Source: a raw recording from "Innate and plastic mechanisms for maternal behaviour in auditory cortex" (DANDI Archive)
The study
The authors ask how much of the auditory cortex's sensitivity to pup distress calls in female mice is innate, and how experience with pups and oxytocin shape it. Virgin females can learn to retrieve isolated pups while co-housed with a mother and litter. Calcium was imaged in excitatory or inhibitory neurons during pure tones, recorded pup calls and calls morphed in tempo.

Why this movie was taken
It is one of many recordings made to compare cortical responses before and after co-housing. Mouse NV60 (C57BL/6 virgin female) was co-housed while slowed calls were played and was imaged 24 h after her first retrieval. Calls with altered intervals between syllables were played; sound times are not stored. The session name includes j8a, a call listed as a prototype; its numbers probably code the morphs, but this is not stated. One grey panel shows in vivo two-photon imaging of a calcium indicator (type not recorded) in excitatory neurons; brighter means higher calcium. Imaging rate 3.9 Hz; the 58.62 s clip is from raw frames 1037-1270 of 1620. A 5-frame (1.3 s) running mean and 1.1 px smoothing blur fast events; flickering grain is photon noise. Contrast is fixed; motion and bleaching are uncorrected. Scale and orientation are unknown.

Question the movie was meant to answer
Do excitatory neurons in auditory cortex change calcium while tempo-morphed pup calls are played, and if so which cells and when?

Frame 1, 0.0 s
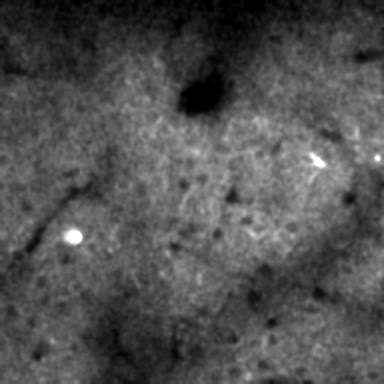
The excitatory neurons of this mouse's auditory cortex form a mesh of dendrites and axons around their cell bodies, and here that mesh carries most of the indicator signal. Spikes open voltage-gated calcium channels, so a firing cell should brighten within a fraction of a second and fade over about a second or more as calcium is pumped out and buffered. Synaptic input and passing axons can raise the neuropil too. The experiment asks whether calls with altered syllable intervals drive these cells in a female that has learned to retrieve. In other virgins, auditory cortex responses to pup calls grew during co-housing up to the onset of retrieval, and were smaller again 24 h later (PMC8387235).

Most somata are dim and few stand out from the neuropil. The small dark gaps are probably weakly labelled cell bodies, nuclei or cross-cut capillaries; the large void and the dark branching line are probably blood vessels, which exclude indicator and shadow deeper tissue. A round, intensely bright body, an elongated one with a thin side process, a small spot near the edge of the field and a faint forked process close to it could all be active at this moment. Overfilled or unhealthy cells with chronically high calcium would look the same, and only change over time can separate these.

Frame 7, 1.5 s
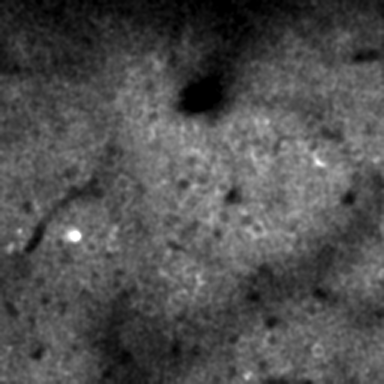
Several excitatory processes lose signal together here, most likely because calcium is falling after activity that began before the clip. The elongated body, its side process, the forked process and the small spot near the edge of the field hold steady until about 0.8 s. By 1.5 s the side process, the forked process and the edge spot are nearly gone and the elongated body is much weaker. The round bright body also shrinks and dims, so its signal is not fixed and chronic filling cannot explain all of it. Membrane pumps and buffers clear calcium over about this time, and the running mean stretches the fall a little.

A small sideways movement of the cortex, less than the width of a capillary, relaxes at about 1 s, so a slight depth change may contribute. However, the central capillary and the cell bodies of the central cluster keep their shape, whereas a change of section large enough to remove such bright structures should alter them too. Without sound times, this activity cannot be tied to a call.

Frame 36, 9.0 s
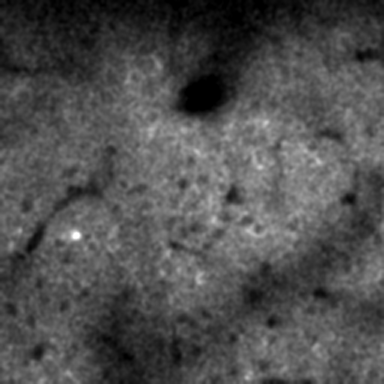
The round bright body behaves like a live cell whose calcium rises and falls, while the tissue around it stays still. It dims to about 2.3 s, brightens again from about 3 to 4 s, then declines to a lower, steady level by about 7 s. The elongated body completes its own fall by about 2.3 s and stays dim. Such staggered time courses in different cells, without a matching change in vessels or neighbouring somata, fit calcium clearance better than a shared shift in depth. The round body stays bright even at its lowest, so strong labelling or a high resting calcium may add to its signal.

A small process in the tissue beyond the long vessel flashes once, from about 3.1 to 4.9 s, roughly doubling near 3.8 s. It is probably a dendrite or axon cut crosswise and carrying a brief calcium rise. Another small spot in the lower tissue brightens weakly near 8.4 s. The neuropil varies by only a percent or two, so no strong population response is evident, and fine changes in the faint capillaries here are no larger than the noise.

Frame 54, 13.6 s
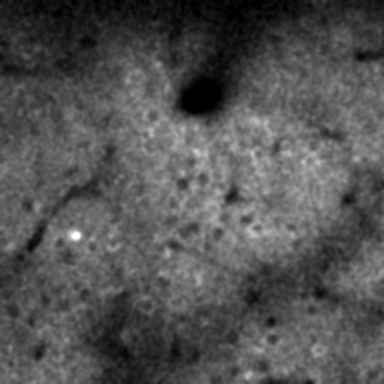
The neuropil brightens broadly at the end of this interval, the first clear sign of activity shared across the excitatory network. After a slight dip near 12.3 s it climbs to a peak around 13.6 s, about 5% above that low, and tissue patches throughout the field rise together. The dark central capillary keeps its shape and the cortex barely moves, so calcium entering many fine dendrites and axons is a better explanation than a change of section. A slow drift in depth or in out-of-focus light cannot be fully excluded. In visual cortex, neuropil calcium is likewise coherent across at least 200 micrometres (PMC5519560).

Small processes in the lower tissue and in the vessel shadow brighten briefly around 11–12 s and 12–13.6 s. The ring-shaped soma in the central cluster keeps a steady bright rim around its dark nucleus, which looks like baseline labelling rather than a response. The round bright body changes little. Sound times are missing, so the broad rise could follow a call, a movement or spontaneous input.

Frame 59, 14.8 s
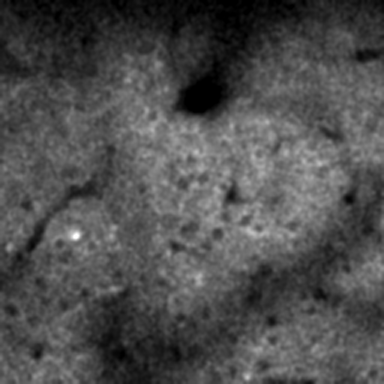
The broad neuropil rise subsides within about a second, as calcium in many fine processes is cleared. It is back near its earlier level by about 14.6 s, with the fall again shared across the field. The quick rise and return, with the central capillary and soma cluster unchanged in shape, fits a short burst of population activity better than drift. It remains possible that a small depth change contributes.

A thin process beside the vessel shadow, probably a dendrite, becomes bright from about 13.6 s and stays bright to the end of the interval. It outlasts the neuropil rise, so this branch is either still active or clearing calcium more slowly than the tissue around it. Apparent changes in the faint rings and thinnest capillaries are within the noise. No soma shows a clear transient, and the round bright body dims slightly.

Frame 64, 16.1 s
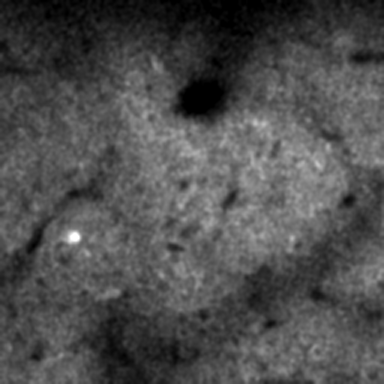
The cortex makes a genuine movement here, and the optical section leaves the level where it cut many cell bodies. From about 15.4 s the tissue slides sideways and the round, dark soma interiors in and around the central cluster blur into neuropil; by 16.1 s most are faint or gone. Over the same second the central capillary and the hooked one become oblique slits, and the vessel beside the round bright cell looks thinner and more broken. Indicator calcium cannot reshape vessels, so movement of the tissue in depth or tilt is the cause of these changes. The mouse may have moved its body, although nothing here records that.

The round bright body grows larger and brighter from about 15.4 s. The shifting section probably contributes, but a calcium rise could too. The process beside the vessel shadow remains bright through the shift. The elongated body does not reappear, so this excursion is not a simple return to the section at the start of the clip.

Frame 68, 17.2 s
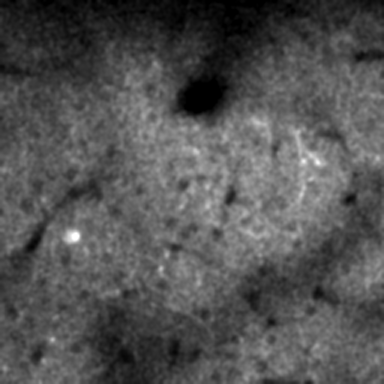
A branched process, probably a dendrite of an excitatory neuron, lights up along much of its visible length as the cortex swings back from its movement. A short bright segment, lying where the elongated body was, brightens slowly from 16.1 s; from 16.9 to 17.2 s a long, thin, beaded branch abruptly joins it. Because the running mean dilutes any sudden change, the underlying rise may be much larger. Back-propagating spikes or a local dendritic spike could open calcium channels along such a branch.

The neuropil is rising at the same time, by several percent over the second, which suggests wider network activity rather than one branch alone. The section is still moving, however: the displacement is largest near 16.4 s and is being undone by 17.2 s, and the central capillary is still slit-like for much of the interval. Depth shift could have brought the branch into plane, and it probably explains part of the round body's change. If calcium is responsible, the signal should keep evolving after the vessels have regained their shape. Without sound times, it cannot be tied to a call.

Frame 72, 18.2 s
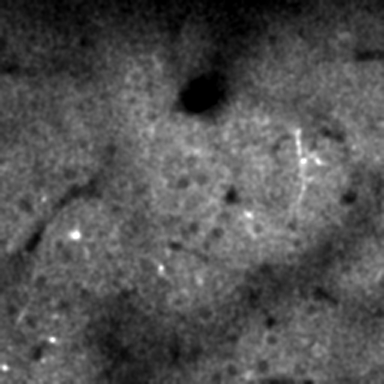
Excitatory processes across the field brighten together, making this the broadest calcium event so far. The branched dendrite climbs to a peak near 17.7–17.9 s, about 1.8 times its resting level in its upper branch. At least five small spots far apart in the lower and left tissue rise over the same half second. The neuropil peaks at 17.7 s, about 5–10% above its level before the event in much of the field. A spot at the ring-shaped soma's edge rises later and more slowly, doubling by 18.2 s, so the sites do not share one time course.

The central capillary has already regained its triangular profile by about 17.4 s and the soma interiors of the central cluster are back. The signal therefore keeps rising and then holds while the structure is steady, which fits calcium entry in many processes rather than a dendrite carried into the section. The event follows directly on the movement, so body movement or arousal could have driven it, but a sound could also have triggered both.

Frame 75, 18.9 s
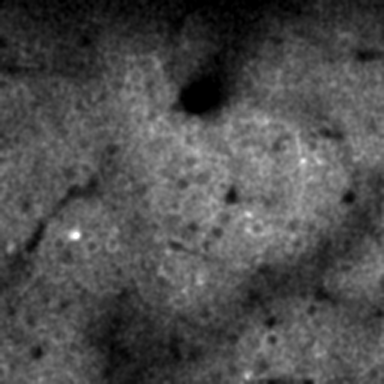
The shared calcium event is now fading, and its parts fade at different rates. The upper beaded branch loses most of its extra signal between 18.2 and 18.9 s, while the branch point falls more slowly and is still bright. The distant spots are nearly gone by about 18.7 s, and the neuropil drops from its peak to about its resting level by 18.4 s. The spot at the edge of the ring-shaped soma peaks only at about 18.4 s, then begins a smooth decline.

The central capillary keeps its triangular profile and the soma interiors stay clear, so falling calcium is the likely cause. A depth shift should remove neighbouring structures together and alter the vessel; instead thin branches clear quickly, as their large surface relative to volume would allow, and thicker sites lag. The brief, shared timing across distant processes points to population activity. Whether a call, a movement or spontaneous input set it off is unknown.

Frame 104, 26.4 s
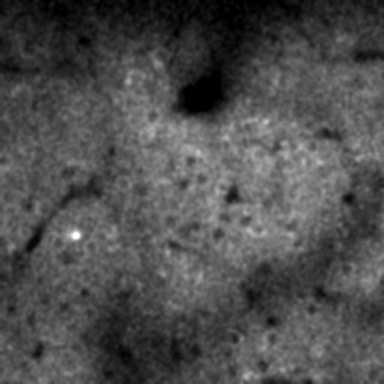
The last of the shared event clears and the excitatory network returns to a quiet baseline. The branch point and the spot at the edge of the ring-shaped soma decline smoothly and reach baseline by about 20.2 s, roughly two seconds after their peak, as expected for calcium being pumped out and buffered. A dark soma interior is visible again beside that spot once the glow has gone. The neuropil dips slightly below baseline near 19.2 s and recovers by about 20.7 s.

The cortex stays at one depth with only small wavering: the central capillary keeps its triangular profile and the soma cluster its pattern to the end. Against that steady background, the round bright body brightens slightly around 22–24 s, and a small spot near the large vessel brightens around 22–23 s; both are weak. The ring-shaped soma's rim shows no rise and decay beyond the noise. No strong population response occurs in the later part of this interval, although weak or brief ones could be missed.

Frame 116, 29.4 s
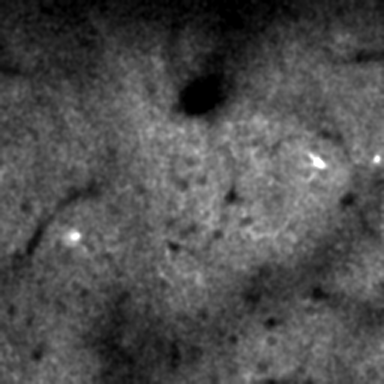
The elongated neuronal structure fires up again, most likely a calcium rise in one soma or thick dendrite. It is dim at 28.4 s, bright by 28.9 s and broader by 29.4 s, when its thin side process also shows. The small spot near the edge of the field rises with it. The pair was also bright together at the start, so they may be two parts of one neuron, or two neurons sharing input; sibling apical branches of single cells in visual cortex are similarly correlated (PMC6974354).

A small sideways movement accompanies the rise, so a change of section could add to it. However, the central capillary and the soma cluster hardly change, and almost nothing elsewhere in the field dims or disappears as a new depth would require. The forked process that was bright beside the pair at the start stays dark now, which argues against simple re-entry into the same section. A faint trace of the elongated structure was present while it was quiet, so it had not left the plane. The neuropil stays flat, so this is local activity rather than a population response.

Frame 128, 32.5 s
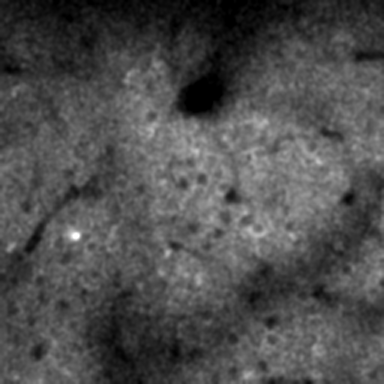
The elongated structure and its partner now clear their calcium. The elongated body stays bright to about 29.9 s, weakens by 30.5 s and is a small, faint spot by 31.0 s; its last glow lingers to about 32.5 s. The spot near the edge of the field falls faster and is nearly gone by 30.7 s. The slow tail in the thicker body and quicker clearance in the small spot fit calcium removal, with the running mean adding about a second of blur.

The central capillary keeps its profile and the soma cluster its pattern through the fall, so the tissue need not have left the section, although the small sideways movement also relaxes. The rim of the ring-shaped soma stays within its usual range of brightness. A weak spot in the lower tissue brightens around 31.3–32.3 s. The neuropil shows no broad rise, so only a small number of processes appear active, and none can be matched to a call.

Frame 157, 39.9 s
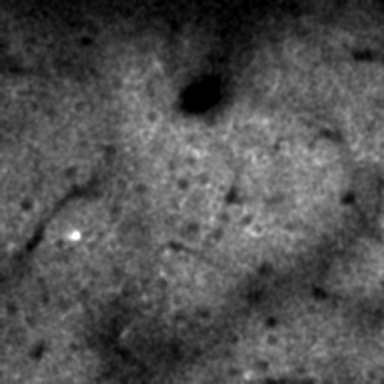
The round bright body shows another brief rise, probably calcium entering an active cell. It swells and brightens quickly from about 35.1 to 36.1 s and is smaller again by 37.4 s. A slight sideways movement of the cortex occurs at the same time, so a better cut may contribute, but nearby vessels and somata keep their form and little else in the field dims. In this mouse's baseline recording, what is probably the same body beside the long vessel repeatedly switches between dim and intensely bright, so chronic filling alone is unlikely.

A small patch between the central cluster and the large vessel lights up next, from about 36.4 to 37.9 s, peaking near 37.1 s at about 1.6 times its resting level. Its later timing sets it apart from the round body and from the movement. The elongated body stays dim. Near the end, from about 39.4 s, thin processes in and beside the vessel shadow begin to brighten and the neuropil starts to climb. The ring-shaped soma shows no change beyond noise.

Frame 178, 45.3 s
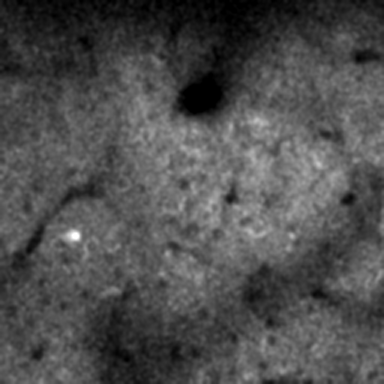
A broad neuropil rise and a sequence of small process events mark renewed activity in the excitatory network. The neuropil peaks at about 40.7 s, about 5% above baseline, and subsides by about 41.5 s. Around it, single sites light up in turn: a spot at the cluster's edge peaks near 41.0 s, one at the top of the cluster is bright from about 41.2 to 42.5 s, and one in the lower tissue from about 42.2 to 43.5 s. That last spot also brightened in the shared event near 18 s. The central capillary and soma cluster keep their shape, and staggered onsets cannot come from one shared shift, so these are probably calcium events in dendrites or axons cut crosswise.

The process beside the vessel shadow brightens again from about 40.2 s, with a long thin extension visible only briefly, and its short segment stays bright to the end. It also glowed at 14–17 s, so it is a recurrently active branch. By 45.3 s soma interiors are beginning to blur as the cortex moves again. No soma shows a clear transient of its own, and no event can be matched to a call.

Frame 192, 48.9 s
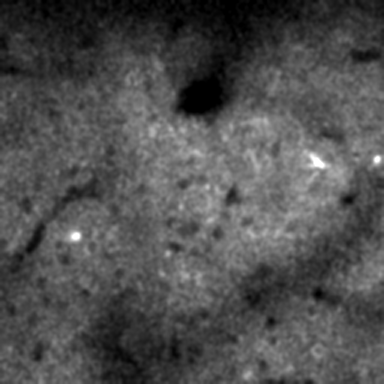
The elongated structure is active twice in quick succession, most likely two separate calcium rises in the same neuron. It brightens from about 45.6 s, peaks near 46.6 s with its faint side process, falls to baseline by 48.1 s, then climbs again and is strongly bright by 48.9 s. The small spot near the edge of the field follows in both cycles, and the outline matches its earlier active states.

The cortex really does move during the first rise: between about 45.3 and 46.3 s the tissue slides slightly, soma interiors in the central cluster blur and the central capillary lengthens. Part of the first brightening could therefore come from a changed section. But the structure stays bright as the cluster recovers after 46.3 s, and it rises a second time while the capillary and many dark soma interiors are well defined. Calcium is the better explanation for both, with movement perhaps accompanying activity. The neuropil shows no broad rise, and without sound times the repetition cannot be linked to calls.

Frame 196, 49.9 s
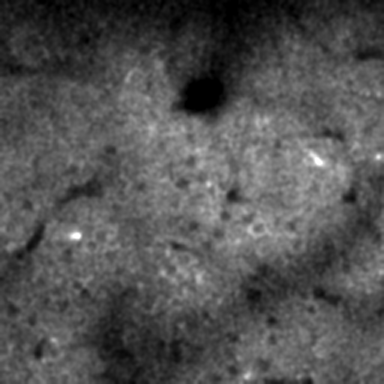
The elongated structure reaches the peak of its second rise and then starts to clear. It continues to brighten until about 49.4 s, its highest level so far, and is thinner and dimmer by 49.9 s; the small spot near the edge of the field peaks with it and falls faster. The cortex drifts sideways over this second, passing from one side of its usual position to the other, yet the structure stays bright through most of that travel. Its signal is therefore not tied to one position of the tissue, which favours calcium.

The neuropil rises across much of the field from about 48.6 s and is about 4% above baseline by 49.9 s, so wider network activity begins as the elongated structure is peaking. The central capillary and the capillary below the cluster change no more than the noise, and the rim of the ring-shaped soma stays within its usual range. Movement and activity occur together here, and the movie cannot say which leads or whether a sound drives either.

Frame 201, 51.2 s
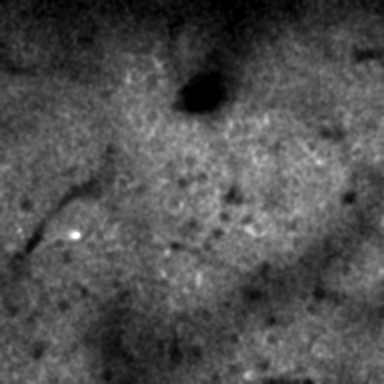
Calcium is clearing from the elongated structure and the wider neuropil together. The elongated body shrinks to a faint spot by about 51 s, falling steeply at first and then more slowly, as removal by pumps and buffers would produce. Its partner near the edge of the field is almost gone by about 50.7 s. The neuropil returns from about 4% above baseline to within 1% by 50.7 s.

The cortex also slides part of the way back toward its usual position, but the central capillary keeps its triangular profile and the dark soma interiors stay visible, so no large change of section is needed. Local differences in how the ring-shaped soma's rim looks are no larger than its ordinary fluctuation, and they give no sign of a response there. The faint spot that remains where the elongated body was shows that the process is still in the plane while inactive. No event here can be matched to a call.

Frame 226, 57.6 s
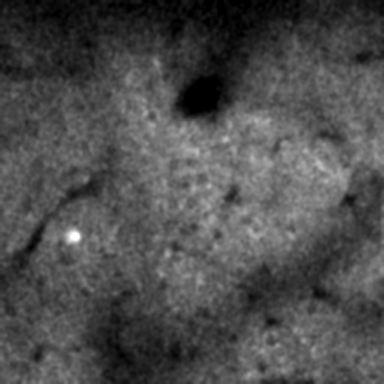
The elongated structure is active once more, and this is the clearest case for a calcium rise. It is dim at 52.2 s, intense at 53.2 s with its side process, and a weak streak by 54.3 s; the spot near the edge of the field rises and falls with it. The cortex hardly moves, the central capillary stays triangular, the soma interiors stay sharp, and nothing in the field dims as the pair brightens. The neuropil stays flat, so the activity is restricted to one neuron or a few.

A modest neuropil rise follows, peaking near 56.1 s at about 2–3% above baseline, and a thin process in the vessel shadow brightens from about 55.3 to 57.1 s. It also brightened near 13 and 40 s, again close to broad neuropil rises, so it may be part of the same shared activity. Then the cortex moves: from about 57.1 s soma interiors in the cluster blur and the tissue slides sideways. The round bright body widens with it, so movement and calcium cannot be separated there. Sound times are missing, so no event can be assigned to a call.

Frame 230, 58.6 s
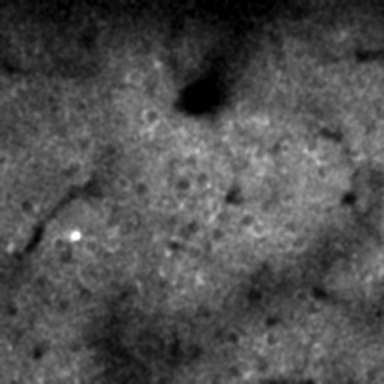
The cortex has probably swung back to the depth where the section cuts excitatory somata through their middles, undoing the shift seen at 57.6 s. Dark soma interiors sharpen in the central cluster from about 58.1 s, and others emerge near the long vessel and the round bright body by 58.4–58.6 s. Meanwhile the round body becomes more compact. A thin streak between the vessels beyond the cluster, probably a dendrite, peaks near 57.9 s and then breaks into spots. Decaying calcium could contribute, but the tissue moves with it.

A soma beside the large vessel gains a bright, complete rim by 58.6 s. A small calcium rise is possible, but many somata become ring-shaped together without the neuropil rising above baseline, so a better cut is likelier. The clip ends with calcium activity seen mainly in processes and neuropil, not in clearly outlined somata. None of it can be assigned to a call, and movement and smoothing could still hide weak somatic responses.

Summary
Excitatory neurons in auditory cortex admit calcium when they spike, so an active cell or process should brighten within a fraction of a second and fade over a second or two while nearby vessels stay unchanged. Several processes did this. An elongated soma or thick dendrite and a distant spot rose and fell together at 0, 29, 46, 49 and 53 s, with the same outline each time; a faint trace stayed in place between events. At 17–19 s a branched dendrite, several distant spots and the neuropil brightened together, and the sites faded at different rates. Small processes lit up singly near 4, 37 and 41–43 s, some of them more than once. The neuropil rose broadly by about 3–7% near 13.6, 17.7, 40.7, 49.8 and 56 s. The round bright body also varied, so it is not simply chronically filled. The cortex truly changed section near 15.5–17, 45.3–46.3 and 57–58 s, when vessels or clustered somata altered and, at the first and last, other structures also dimmed; smaller slides occurred at 0, 29, 36 and 49–50 s.

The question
Yes, excitatory processes very probably change calcium during this clip, but the movie does not show that tempo-morphed calls cause it. The elongated structure and its partner are the most reliable: at 53 s they brighten while vessels and somata stay still and nothing dims. The broadest event is at 17–18.5 s. Clearly outlined somata, such as the ringed one near the central capillary, show no convincing transient of their own. Sound times are missing, and the broad rises are unevenly spaced, so neither can be assigned to calls. Movement just before the 17 s event and during some others leaves arousal or body movement as rival causes. Weak or brief somatic responses could be hidden by smoothing. One clip cannot show effects of co-housing; in other virgins, auditory cortex responses to pup calls grew up to retrieval onset and were smaller 24 h later (PMC8387235), the stage imaged here.

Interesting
1. The elongated structure and its distant partner rise together five times. They may be parts of one neuron, as sibling apical branches in visual cortex are similarly correlated (PMC6974354), or two cells sharing input. Confidence in calcium: moderate to high; in one neuron: low. A z-stack with sparse labelling and a calcium-independent label would test both.

2. Neuropil and scattered processes brighten together, most strongly at 17–18.5 s, just after a movement. This may be a population response to movement, arousal or a call; neuropil calcium in visual cortex is also coherent over at least 200 micrometres (PMC5519560). Confidence in shared activity: moderate; cause unknown. Sound onsets, pupil and running records, and silent trials would separate these.

3. The lower-tissue spot and the process beside the vessel shadow light up repeatedly, sometimes apart from the broad rises, suggesting local dendritic or axonal events or activity of cells whose somata lie outside the section. Confidence: low to moderate. Unsmoothed, motion-corrected traces and imaging of soma and branch together would test it.

